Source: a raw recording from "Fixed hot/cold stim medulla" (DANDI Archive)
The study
Live larval zebrafish were imaged by two-photon microscopy while the water flowing past them was warmed and cooled, to ask how neurons of the medulla represent hot and cold stimuli. Hindbrain planes were recorded one after another, each during its own run of a similar temperature sequence of about 18 min.

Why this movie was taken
It is one recording of many, not chosen for what it shows, and may be uneventful. Fish 92, 5 days post fertilisation, nac -/-; Elavl3-H2B:GCaMP6s; plane index 3, aimed at the medulla but possibly including neighbouring regions. One grey panel: each small spot is a neuronal nucleus, brighter when its neuron is active. There are 171 frames of 6.3 s (15 raw frames averaged), 0-1068 s, at 0.893 µm per pixel. Approximate temperatures: 24 °C at start; 18 at 77 s; 24.5 at 100 s; 30 at 163 s; 27 at 193 s; 32 at 220 s, then near 31 to 293 s; cooling to 18 by 418 s, held to 497 s; 25 from 542 to 628 s; 32 from 661 to 737 s; 25.5 at 806 s; 18 from 925 to 969 s; 28 at 1007 s; 24.6 at 1052 s; 29 at the end. Averaging hides fast events; fine speckle is photon noise; motion and bleaching are uncorrected, and focus may drift. Contrast is fixed; the view may be rotated or mirrored.

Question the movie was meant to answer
Does nuclear calcium fluorescence in this plane change with water temperature, and if so in which cells and when?

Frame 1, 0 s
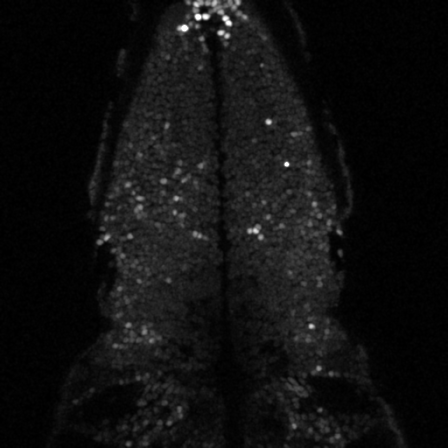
The hindbrain of a 5-day-old zebrafish lies here as two halves of densely packed neurons on either side of a dark midline that holds few labelled nuclei. The narrow end is probably caudal, where the medulla tapers toward the spinal cord; the broad end, with dark cell-poor areas that are probably neuropil, may include cerebellum or neighbouring regions. Almost every neuron carries GCaMP6s on histone H2B. When a neuron fires, calcium enters through voltage-gated channels and reaches the nucleus, so the signal reports activity slowly and outlasts the spikes.

In larval zebrafish generally, trigeminal and other somatosensory neurons sense temperature and pass it to hindbrain circuits that adjust swimming. Warming and cooling the water will test whether medullary neurons follow absolute temperature, its rate of change, or neither.

At about 24 °C most nuclei are dim, suggesting low activity. A sparse minority are bright: a tight midline group at the narrow end, a few isolated cells, a small cluster beside the midline, and scattered lateral cells, unevenly matched between the two sides. These may be tonically active or simply express more indicator; one frame cannot separate the two, and no thermal response can be judged yet.

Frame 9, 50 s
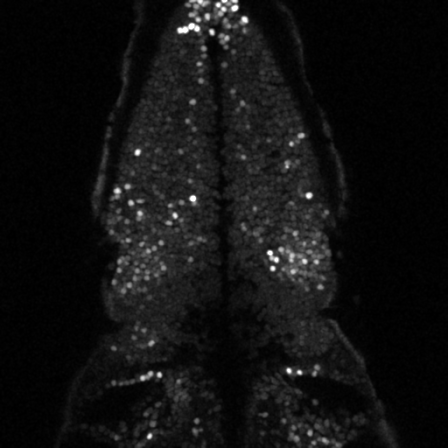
Medullary neurons fire in successive groups around the start of cooling, rather than all brightening together. By 19 s, while the water is still steady near 24.3 °C, a compact group on one side lights up, then dims, so this firing is spontaneous or motor-related rather than a cooling response. At 31 s, as cooling has barely begun, many scattered neurons on both sides brighten at once and have largely faded by 44 s. So brief a bilateral event, fading about as fast as nuclear GCaMP6s clears, fits a shared burst, perhaps tied to a swim attempt; no behaviour is shown.

From 44 to 50 s, below about 22.5 °C, dense lateral populations in the broader medulla brighten on both sides, more strongly on one, while scattered neurons beside the midline toward the narrow end also stand out. This slower, regional build-up is the better candidate for a cooling response, but spontaneous or motor-related activity remains possible until another cooling repeats it.

The focal plane shifted between 0 and 6 s, so the first frame is a poor baseline for individual cells.

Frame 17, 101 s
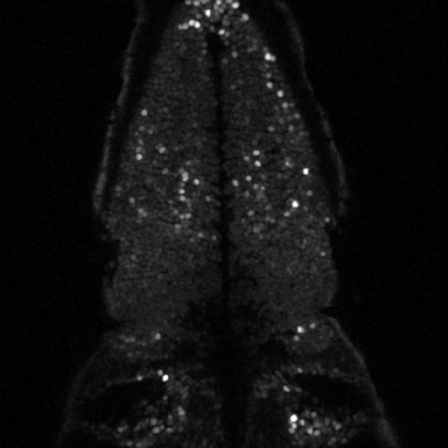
The medulla swaps one active population for another as the water turns from cooling to warming. The two dense lateral groups stay active and recruit more neurons until 82 s, then go nearly silent by 94 s, shortly after the 18 °C minimum. Several isolated neurons nearer the midline strengthen and drop out with them, and the midline group at the narrow end partly dims. The tissue outline holds steady, so a large focus shift is an unlikely cause.

Sustained firing through the cooling, ending with the rewarming, strengthens the case for a cooling response. Cold level and falling temperature cannot be separated, because the water barely paused at 18 °C.

By 94–101 s different neurons are active: a lateral row toward the narrow end, much stronger on one side, and paramedian cells on both sides. They probably respond to warming or to relief from cold, though swim-related firing could also recruit them. The next warming, toward 30 °C, will test this.

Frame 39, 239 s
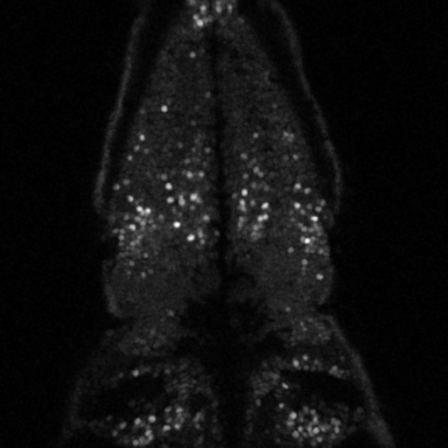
Warming toward 30 °C and then 32 °C recruits medullary neurons in two steps, lateral first and paramedian second. Before that, as the water drifts down to about 23.5 °C, the dense cold-responsive groups regain a faint glow by 132 s and lose it by 144 s, once warming begins. A compact lateral group lights up on one side by 138 s, within seconds of the turn to warming, and its counterpart has joined by 163 s. These heat-active clusters sit some 20 µm caudal to the cold-active groups and share few nuclei with them, so they are probably different neurons. Both are weaker at 195 s, near the 27 °C dip. During rapid reheating the paramedian columns follow, one side at 201 s and both by 214 s, and at 239 s, near 32 °C, they and the lateral clusters remain bright.

The lateral clusters follow the rise, dip and rise, so they probably carry heat input. The paramedian columns could be heat-driven too, or premotor neurons engaged by swimming at high temperature: nuclei are streaked along the body axis at 207 s, so the fish probably moved as the columns lit up. Some cells may have come into focus with that movement, though such strong bilateral recruitment suggests real activity.

The caudal lateral row seen at 101 s does not return, which weakens the earlier warming interpretation; relief from cold or swimming fits better.

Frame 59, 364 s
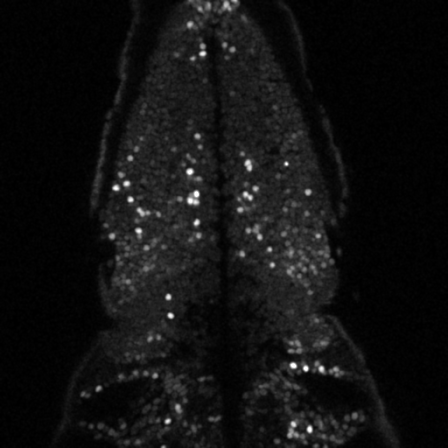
Medullary heat responses adapt before the water cools. The heat-active lateral clusters lose about half of their bright nuclei on both sides by 258-270 s, still near 31 °C, so most of these neurons probably signal warming or a transient heat response, rather than absolute temperature as a steady "heat input" would. A short lateral chain on one side outlasts them, staying bright to 346 s, well into cooling; persistent firing or high indicator expression could explain it.

One paramedian column stays active throughout, while the other flickers, flaring at 289 s, dimming, and flaring again at 302 s before it shrinks by 320 s. The first flare comes while the water is still near 31 °C, so cooling did not trigger it. Such brevity fits intermittent swim drive or fluctuating heat input better than coding of a temperature change.

By 346 s, rostral neurons beside the dark neuropil begin to brighten. At 364 s, near 25 °C, they are stronger, and the dense cold-active lateral neurons are active on both sides, again unevenly, much as during the first cooling. This supports a cooling response starting before real cold, but the tissue shifted slightly after 346 s, so some cells, including new caudal ones, may simply have entered focus.

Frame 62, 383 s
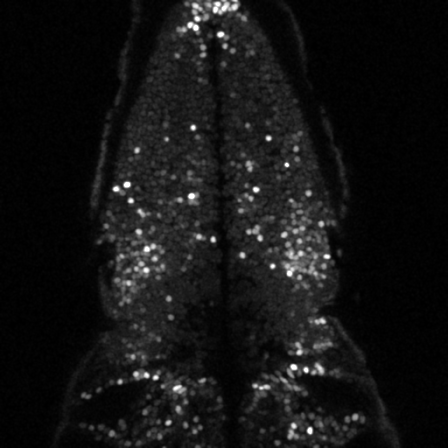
The cooling response is now recruiting medullary neurons in large numbers, as the water falls from about 25 to 22.5 °C. The dense lateral groups gain active cells from 371 s, first on the side that already led, and by 383 s both are crowded with bright nuclei. Because the same nuclei stay in register while this builds, real calcium entry is more likely than the focus change I worried about at 364 s. This repeats the first cooling, again unevenly between sides, and makes chance or a single swim less likely.

The caudal midline group also expands from 377 s, fitting its partial dimming on the earlier rewarming, and rostral neurons bordering the neuropil join by 383 s.

Other neurons go the opposite way. The paramedian columns fade after 371 s, and two isolated neurons on one side decline steadily, probably as calcium clears after earlier firing, though cold suppression is possible. The coming hold at 18 °C should help separate cold level from falling temperature.

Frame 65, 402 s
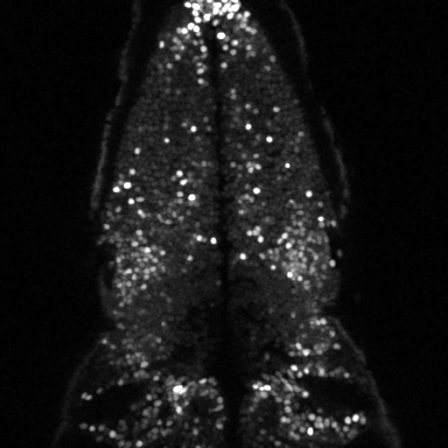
The cooling response is now spreading caudally through the medulla as the water falls from about 22 °C to just under 20 °C. The caudal midline group gains active cells at each step from 390 s, and by 402 s many neurons flank it on both sides. Nearby isolated nuclei stay in register, so this probably reflects calcium entry rather than focus. These neurons may need colder water than the lateral groups, or receive the signal later through slower circuits.

The lateral groups remain active without growing much brighter. On the leading side, some of the brightest cells weaken while others toward the midline join, hinting that early responders adapt as later ones take over.

Paramedian neurons, fading at 383 s, light up again on both sides by 402 s, including several not active before. Cold-evoked swim drive could explain them, as could cooling input.

Rostral changes are less secure: nuclei bordering the neuropil appear and vanish from 396 s as the tissue shifts slightly there.

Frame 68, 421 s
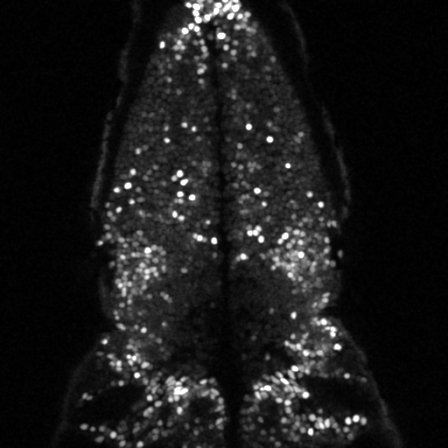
The cooling response is now extending to more rostral neurons as the water reaches about 18 °C. Rostrolateral clusters between the dense lateral groups and the neuropil gain active cells on both sides from 408 s and are brighter by 421 s. Several of these nuclei stay in register as they brighten, so calcium entry is likely. Some newly visible cells at the outer edge by 421 s could reflect a slight focus change. These neurons may need colder water or receive the signal late, so the spread is not simply caudal, as I implied at 402 s.

Both dense lateral groups are still growing: each gains several bright nuclei by 421 s, and their overall activity is nearly equal on the two sides. The rostral recruitment therefore adds to the earlier response rather than replacing it, even though individual early responders trade places with neighbours.

The caudal midline group holds without clear further spread. Paramedian neurons split: several caudal ones fade, while others nearer the lateral groups persist or join, so they are not one uniform swim-driven population.

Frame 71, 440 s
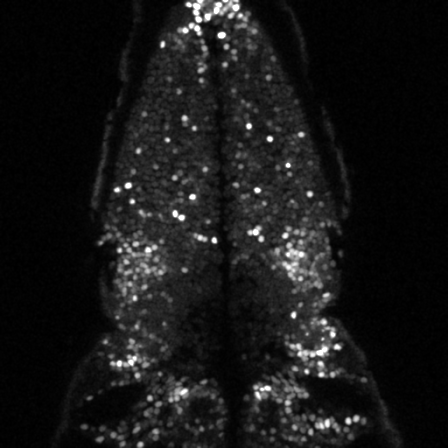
Now that the water is holding near 18 °C, the cooling response is separating into transient and sustained parts. Paramedian neurons on one side, bright at 421 s, fade through 427 s and are mostly dim by 433 s, as do a cell beside the midline near the neuropil and several outer caudolateral neurons. Neighbouring isolated nuclei stay bright and in place, so calcium is probably clearing after these neurons stopped firing. They may report falling temperature, or swim drive that has ended.

The dense lateral groups stay active on both sides about 20 s into the hold. They went quiet within about 12 s on the first rewarming, so slow calcium clearance alone is unlikely; they probably carry some cold-level signal, though slow adaptation remains possible. The caudal midline core also persists, while cells flanking it weaken.

Rostrolateral neurons diverge: one side brightens into a ring by 427 s, while the other contracts to a short row. A slight focus shift could contribute there.

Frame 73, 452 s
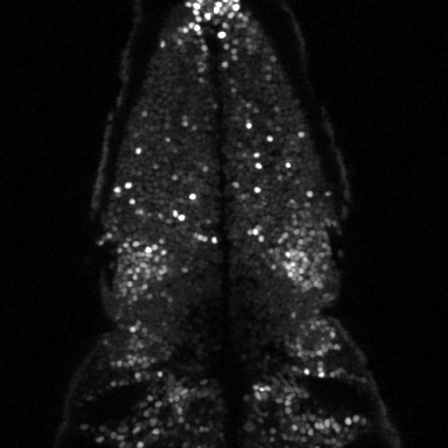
The rostrolateral neurons are leaving the cold response while the water stays near 18 °C. The ring on one side and the short row on the other both dim from 440 through 446 to 452 s, along with an isolated neuron beside the ring and some cells bordering the neuropil. The ring's nuclei remain recognisable as they fade, so they have probably stopped firing and are clearing calcium. Joining late but not lasting, these neurons look like a delayed, adapting response to cooling rather than a cold-level signal; this also makes the side difference at 440 s look like a difference in timing.

The dense lateral groups and caudal midline core remain active about 35 s into the hold, strengthening the case for sustained cold coding. Activity within the lateral groups still shifts between cells.

Several isolated paramedian neurons fade on one side, while two light up on the other by 452 s. With temperature steady, spontaneous or swim-related firing is a likelier cause.

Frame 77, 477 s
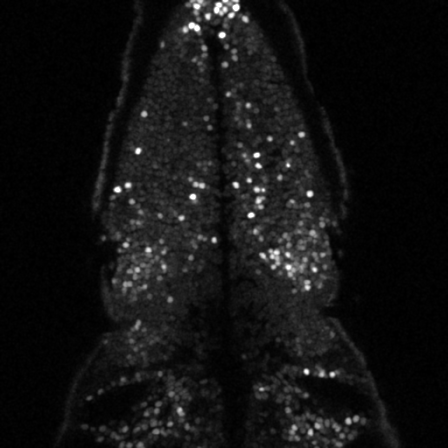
The sustained cold response is weakening on one side and changing membership on the other, although the water stays near 18 °C. On the side without the earlier ring, the dense lateral group dims gradually from 459 s, losing about a third of its bright nuclei, though many remain moderately active. Its counterpart stays active, but from 465 s its strongest activity includes a new cluster at its medial edge, while many former bright cells weaken. I therefore overstated sustained cold coding at 452 s: the population still signals about 60 s into the hold, but many individual neurons adapt as others join. The caudal midline core remains bright while some flanking cells fade.

The rostrolateral ring is nearly gone by 465 s, confirming its transient response.

Paramedian neurons build a column on the ring side from 465 to 477 s, with a smaller group opposite joining by 471-477 s, while older active cells fade. Because this begins under steady cold and lasts over 10 s, repeated swim drive or slow internal activity is likelier than a direct response to temperature change.

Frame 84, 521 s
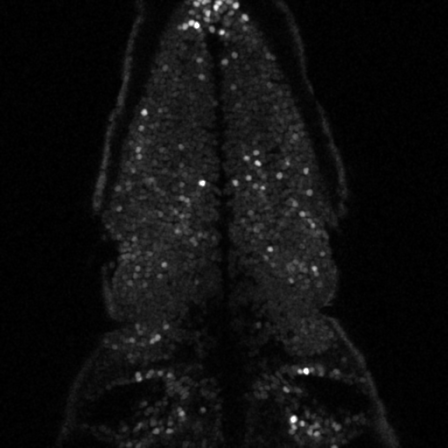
The lateral cold response is shutting down as rewarming starts. Both dense lateral groups are broadly active at 490 s, so the one-sided weakening I noted at 477 s was not a lasting decline. They thin from 503 s and are nearly silent by 521 s, around 21 °C. During cooling, at 383 s, they were crowded with active cells in slightly warmer water, near 22.5 °C. Their firing therefore depends on thermal direction or history, not cold level alone. The caudal midline core persists.

The paramedian columns trade sides: one fades through 490 s as its counterpart lights up, peaks around 496 s and fades by 515 s, then a few cells relight on the first side by 521 s. Because the swap begins under steady cold, it is probably internally generated, which is likelier than the repeated swim drive I proposed. In other larvae a turn-biasing oscillator alternates sides and switches more slowly in colder water (PMC10171858), but its core lies in rhombomeres 2-3 (PMC4841782), apparently rostral to these columns. Eye-position neurons of rhombomeres 7-8, whose leftward- and rightward-tuned cells lie in opposite halves of the hindbrain (PMC6936144), are another candidate.

A faint caudal lateral row appears by 515–521 s, tentatively supporting relief from cold, though a slight tissue shift could contribute.

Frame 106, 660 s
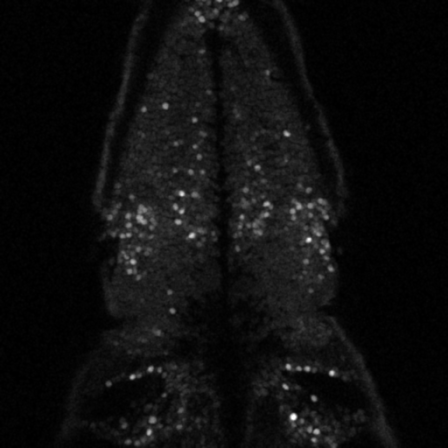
Heating is recruiting medullary neurons on both sides again, after a spell near 25 °C that was broken by two brief bilateral bursts. At 540 s, as rewarming ends, and at 603–609 s, with the temperature steady, dozens of neurons across the caudal medulla and both paramedian regions fire together, then mostly fade within one frame, while rostral lateral regions stay dim. Streaked or blurred nuclei around each burst suggest the fish moved, so these are probably swims or struggles.

The lateral groups are almost silent at 547 s. A few of their cells are active from 565 to 616 s at steady temperature, so they have some spontaneous firing. By 635 s, just after warming begins, the heat-active lateral clusters light up on both sides, one more strongly, while paramedian neurons remain sparse. By 660 s, near 32 °C, both lateral clusters and both paramedian columns are active, repeating the lateral-then-paramedian order of the first heating. Most paramedian nuclei active at 645–660 s sit where heat-active nuclei lay before, whereas those in the 603–609 s burst match those places no better than chance. The columns therefore probably contain a heat-recruited set that differs from the burst neurons, although nuclei streak again at 653 s and heat-evoked swimming could still drive it. Focus drifted between 528 and 616 s but looks fairly stable afterward.

The caudal midline group stays bright near 25 °C, then dims by 660 s. Heat may suppress it; cold level alone does not explain its activity. The faint caudal lateral row has faded by 565 s, which fits brief relief from cold.

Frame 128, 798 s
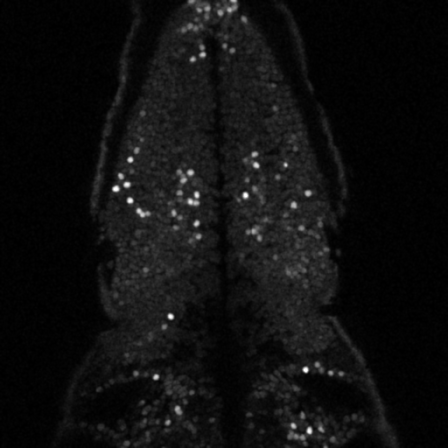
Medullary heat responses are separating by duration. Lateral groups thin unevenly between 685 and 729 s while the water stays near 32 °C, supporting adaptation. Paramedian columns remain active on both sides throughout the hold, so they may carry sustained heat input or prolonged swim drive. At 754 s, soon after cooling begins, lateral clusters relight, more strongly on one side, then largely go quiet by 773 s; spontaneous or swim-related firing could explain so brief an event.

A one-sided lateral chain emerges by 685 s, builds through 754 s and stays bright at 798 s, near 26 °C. Its return after a second heating argues against high expression alone, which I allowed at 364 s, and suggests firing that outlasts heat.

The caudal midline group recovers from 754 s and expands by 798 s, strengthening the case for heat suppression. The dense cooling response has not returned, so falling temperature alone is probably insufficient. The paramedian columns are sparser by 798 s, though a focus shift after 773 s may change which of their cells are visible.

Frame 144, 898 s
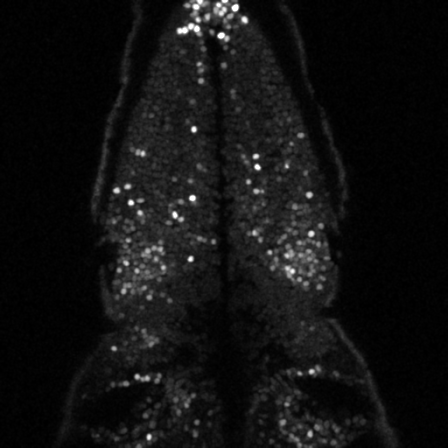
The dense lateral cooling response has returned on both sides, a third time, as the water falls from about 24 to 21 °C. These groups are weakly active at 817-829 s, chiefly on one side, then quiet by 867 s. That side leads again at 880 s, and both are crowded with active nuclei by 898 s. Cooling from 32 °C was slower this time, lingering near 24 °C, and recruitment came in colder water than the 25-22.5 °C seen at 364-383 s. These neurons therefore probably combine cold level with cooling rate and thermal history.

The caudal midline group brightens from 848 to 867 s, during the slow drift just below 25 °C and before the faster cooling begins. It precedes the lateral groups, so my suggestion at 402 s that it needs colder water or a later signal looks wrong.

Paramedian activity changes sides in nearly steady water: a column on one side at 836 s is gone by 848 s, and its counterpart is active from 854 to 867 s, as in the swap during the earlier cold hold. Both are sparse by 873 s, then scattered cells light up by 898 s, fitting renewed swim drive or cooling input. Part of the one-sided lateral chain persists, weakening its link to heat. A caudal lateral row flares at 880 s during cooling, so such activity, if it is the earlier row, is not specific to relief from cold.

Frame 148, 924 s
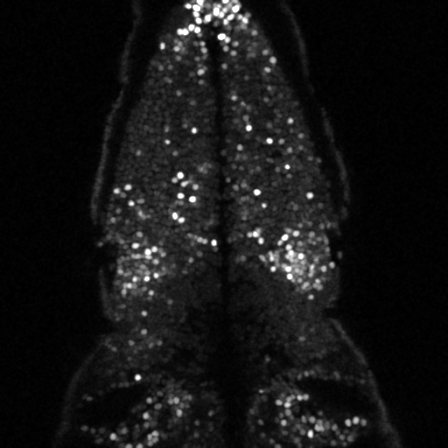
The cooling response is now entering a second, stronger wave as the water falls from just under 20 °C to about 18 °C. The dense lateral groups dip at 905 s, then brighten from 911 to 924 s on both sides, somewhat more strongly on one. Cells at that group's medial edge, weak at 898 s, are among the brightest by 917 s, so deeper cold probably recruits further neurons as well as driving those already active.

The caudal midline group also expands, and from 905 s neurons flanking it light up on both sides. They did this at similar temperatures at 402 s, so my 898 s correction applies only to the early core; the flanking cells may indeed need colder water or a later signal.

Paramedian neurons swap membership: a caudal pair on one side fades by 917 s as a compact cluster opposite lights up through 924 s. Because neighbouring nuclei stay in register, this is probably real firing, from alternating turn-related circuits or cold-evoked swim drive.

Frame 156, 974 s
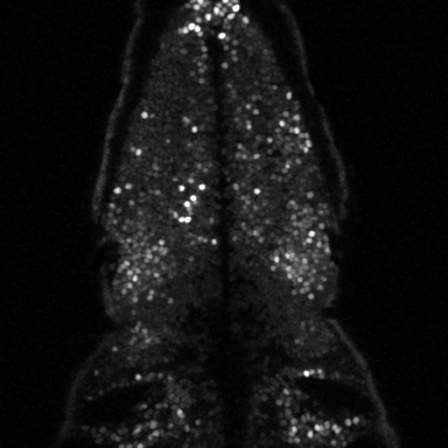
The cold response is adapting through the 18 °C hold, and a caudal population joins as rewarming begins. The dense lateral groups stay active on both sides, but from 930 to 955 s many of their brightest neurons weaken into a more even, moderate glow. A medial cluster on the leading side flares at 967 s, then dims. As in the earlier hold, the population probably keeps signalling cold while individual neurons adapt and others join.

Around the caudal midline, the flanking neurons fade again while the core persists, so they probably report arriving cold rather than steady cold.

Paramedian neurons again change membership under steady cold: the upper cells of one cluster dim by 949 s, its lower pair persists, and neighbours light up by 967 s. Internal or swim-related drive fits best.

At 974 s a one-sided caudal lateral row lights up abruptly, seconds after rewarming starts. Nearby nuclei stay in register, so this supports relief from cold, though the 880 s flare remains an exception.

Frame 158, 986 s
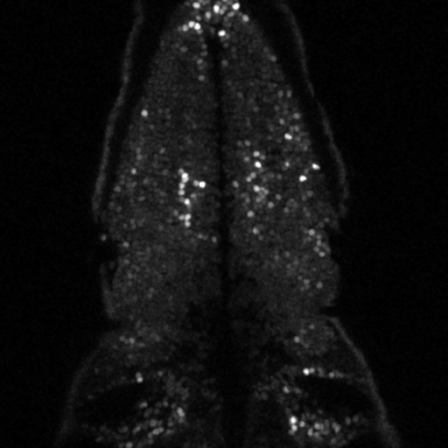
The sustained cold response is switching off on both sides as the water rewarms to about 21 °C. The dense lateral groups have dimmed by 980 s, with their nuclei still in register, and are nearly silent by 986 s apart from a few outer cells on the leading side. This third shutdown is not much slower than nuclear calcium clears, so firing probably stopped almost as soon as warming began, through lost cold input or active inhibition. At about the same temperature on the way down, at 898 s, these groups were crowded with active nuclei. As on the previous rewarming, their firing therefore follows thermal direction or history as well as cold level.

The caudal midline core persists. The caudal lateral row is already fading at 980 s, fitting a brief response to relief from cold.

Paramedian neurons opposite the active cluster light up from 980 s and form a column by 986 s, making activity bilateral. Early warming input or swim drive fits better than strict alternation, though a slight shift after 980 s makes the apparent membership changes in the older cluster uncertain.

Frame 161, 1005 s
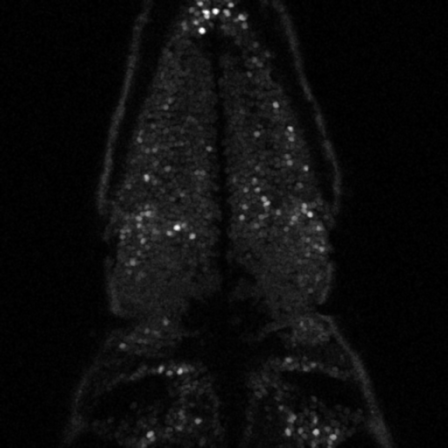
As the water warms from about 21 to 28 °C, medullary neurons fire in a broad burst on both sides, probably a strong swim or struggle. By 993 s the tissue moves and nuclei blur, while more lateral neurons light up caudally. By 999 s scattered neurons fill the caudal medulla and paramedian columns on both sides, yet the rostral lateral regions stay dim; a focus change alone would not readily produce so regional a pattern. Motor drive best explains movement and bilateral firing together. Rapid warming may have triggered it, but a similar burst at 603–609 s came at steady temperature.

By 1005 s most of these cells have lost about three quarters of their rise within one frame. The bursts at 31 and 603–609 s faded equally fast, so the neurons have probably just stopped firing and cleared their nuclear calcium. The outline has also narrowed, so a plane shift may add to the loss. Lateral clusters now visible on both sides fit the earlier heat response, but may simply have entered focus.

The caudal midline group remains bright, so any heat suppression has not clearly begun. The paramedian column seen at 986 s now looks more like early swim drive than warming input.

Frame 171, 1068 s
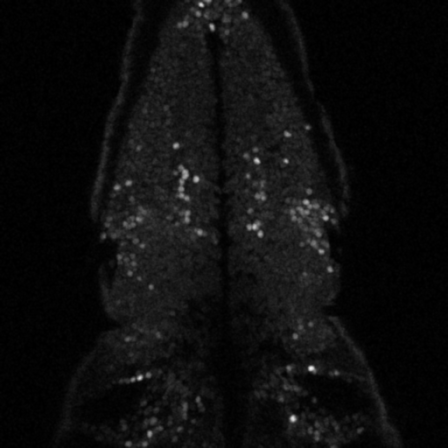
The heat-active lateral neurons stay active past the 28 °C peak, dim, and are bright again in the final rewarming to about 29 °C. From 1018 to 1037 s both lateral clusters hold or gain bright nuclei in register, even after the water starts to cool near 1024 s. Because some brighten rather than merely clear calcium, firing probably continues. A similar relighting early in cooling at 754 s makes the spontaneous or swim explanation I offered then less likely. By 1049 s both clusters are weaker, and a caudal lateral trio on one side lights up through 1055 s, near the temperature minimum; its cause is unclear.

At 1068 s paramedian columns line both sides and one lateral cluster is crowded, matching earlier heatings, although fewer than half of the paramedian nuclei sit where heat-active nuclei lay before. The outline has also widened, so the plane has probably shifted back and these cells may have entered focus rather than just been recruited. The same shift weakens the apparent dimming of the caudal midline group as evidence of heat suppression.

Overall, the dense cold-active lateral groups show the most repeatable thermal response, followed by the lateral heat clusters. Paramedian neurons mix a heat-recruited set with others that fire in bursts of probable motor drive.

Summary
In larval zebrafish generally, sensory neurons pass water temperature to hindbrain circuits that adjust swimming. Here, dense lateral medullary groups on both sides fired with each cooling: about 44-82 s, 364-503 s and 880-974 s. They fell nearly silent soon after rewarming began (94, 521 and 986 s). During the 18 °C holds the population stayed active while individual cells adapted and others joined; in the second cooling, rostrolateral neurons joined late and dropped out by about 465 s.

Heating recruited separate lateral clusters, some 20 µm caudal to the cold-active groups and sharing few nuclei with them (138-239 s and 635-660 s), followed by paramedian columns. Many lateral cells adapted while the water stayed hot, whereas the paramedian columns outlasted them in the second hold. About nine in ten paramedian nuclei active in the second heat lay where heat-active nuclei lay in the first.

Brief bilateral bursts across the caudal medulla came at 31, 540, 603-609 and 999 s, one of them at steady 25 °C. Tissue movement around the last three suggests swims or struggles. The 603-609 s burst used mostly different paramedian neurons from the heat response.

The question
The movie answers this largely yes. Nuclear fluorescence does change with temperature. The clearest evidence is the lateral cold response: crowded at 383 s, still active at 477 s, nearly silent at 521 s, and back at 898 s. Lateral heat responses recur at 239 and 660 s; 1068 s fits, but the plane had shifted. The caudal midline group is bright in the cold and at 24-25 °C, and dimmer at 660 and 1068 s. Another plane of this fish, and one from a second fish, also show a lateral cold response that ends on rewarming.

The movie does not cleanly separate temperature level from its rate or history, or paramedian heat input from heat-evoked swimming, because no behaviour was recorded. Temperatures are approximate and the focal plane drifts.

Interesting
1. Cold neurons show apparent thermal hysteresis. Near 21-22 °C they were crowded during cooling (383 and 898 s) but nearly silent during rewarming (521 and 986 s), perhaps through adapting input or inhibition triggered by warming. I am fairly sure of the pattern, which recurs in the other plane and the second fish, but not of its cause. Matched ramps at several rates, with temperature measured at the fish and inhibition blocked, would test this.

2. Paramedian columns traded sides during steady cold (477-503 s) and again near 24.5 °C (836-867 s). A turn-biasing oscillator alternates this way and slows in the cold in other larvae (PMC10171858), but its core lies in rhombomeres 2-3 (PMC4841782), apparently rostral to these columns. Eye-position neurons of rhombomeres 7-8 (PMC6936144) are an alternative. The swaps are clear, their identity uncertain. Recording tail and eye movements over many cycles at constant temperatures would tell these apart.

3. The caudal midline group expands in cold and dims in heat, perhaps reflecting an autonomic or arousal population inhibited by warmth. Its brightness changed more than twofold while dim tissue nearby changed by about a fifth, so GCaMP's own temperature dependence is unlikely to explain it all. Confidence is moderate, because focus shifts could contribute. Volumetric imaging with a calcium-insensitive nuclear marker, followed by transmitter labelling, would help.

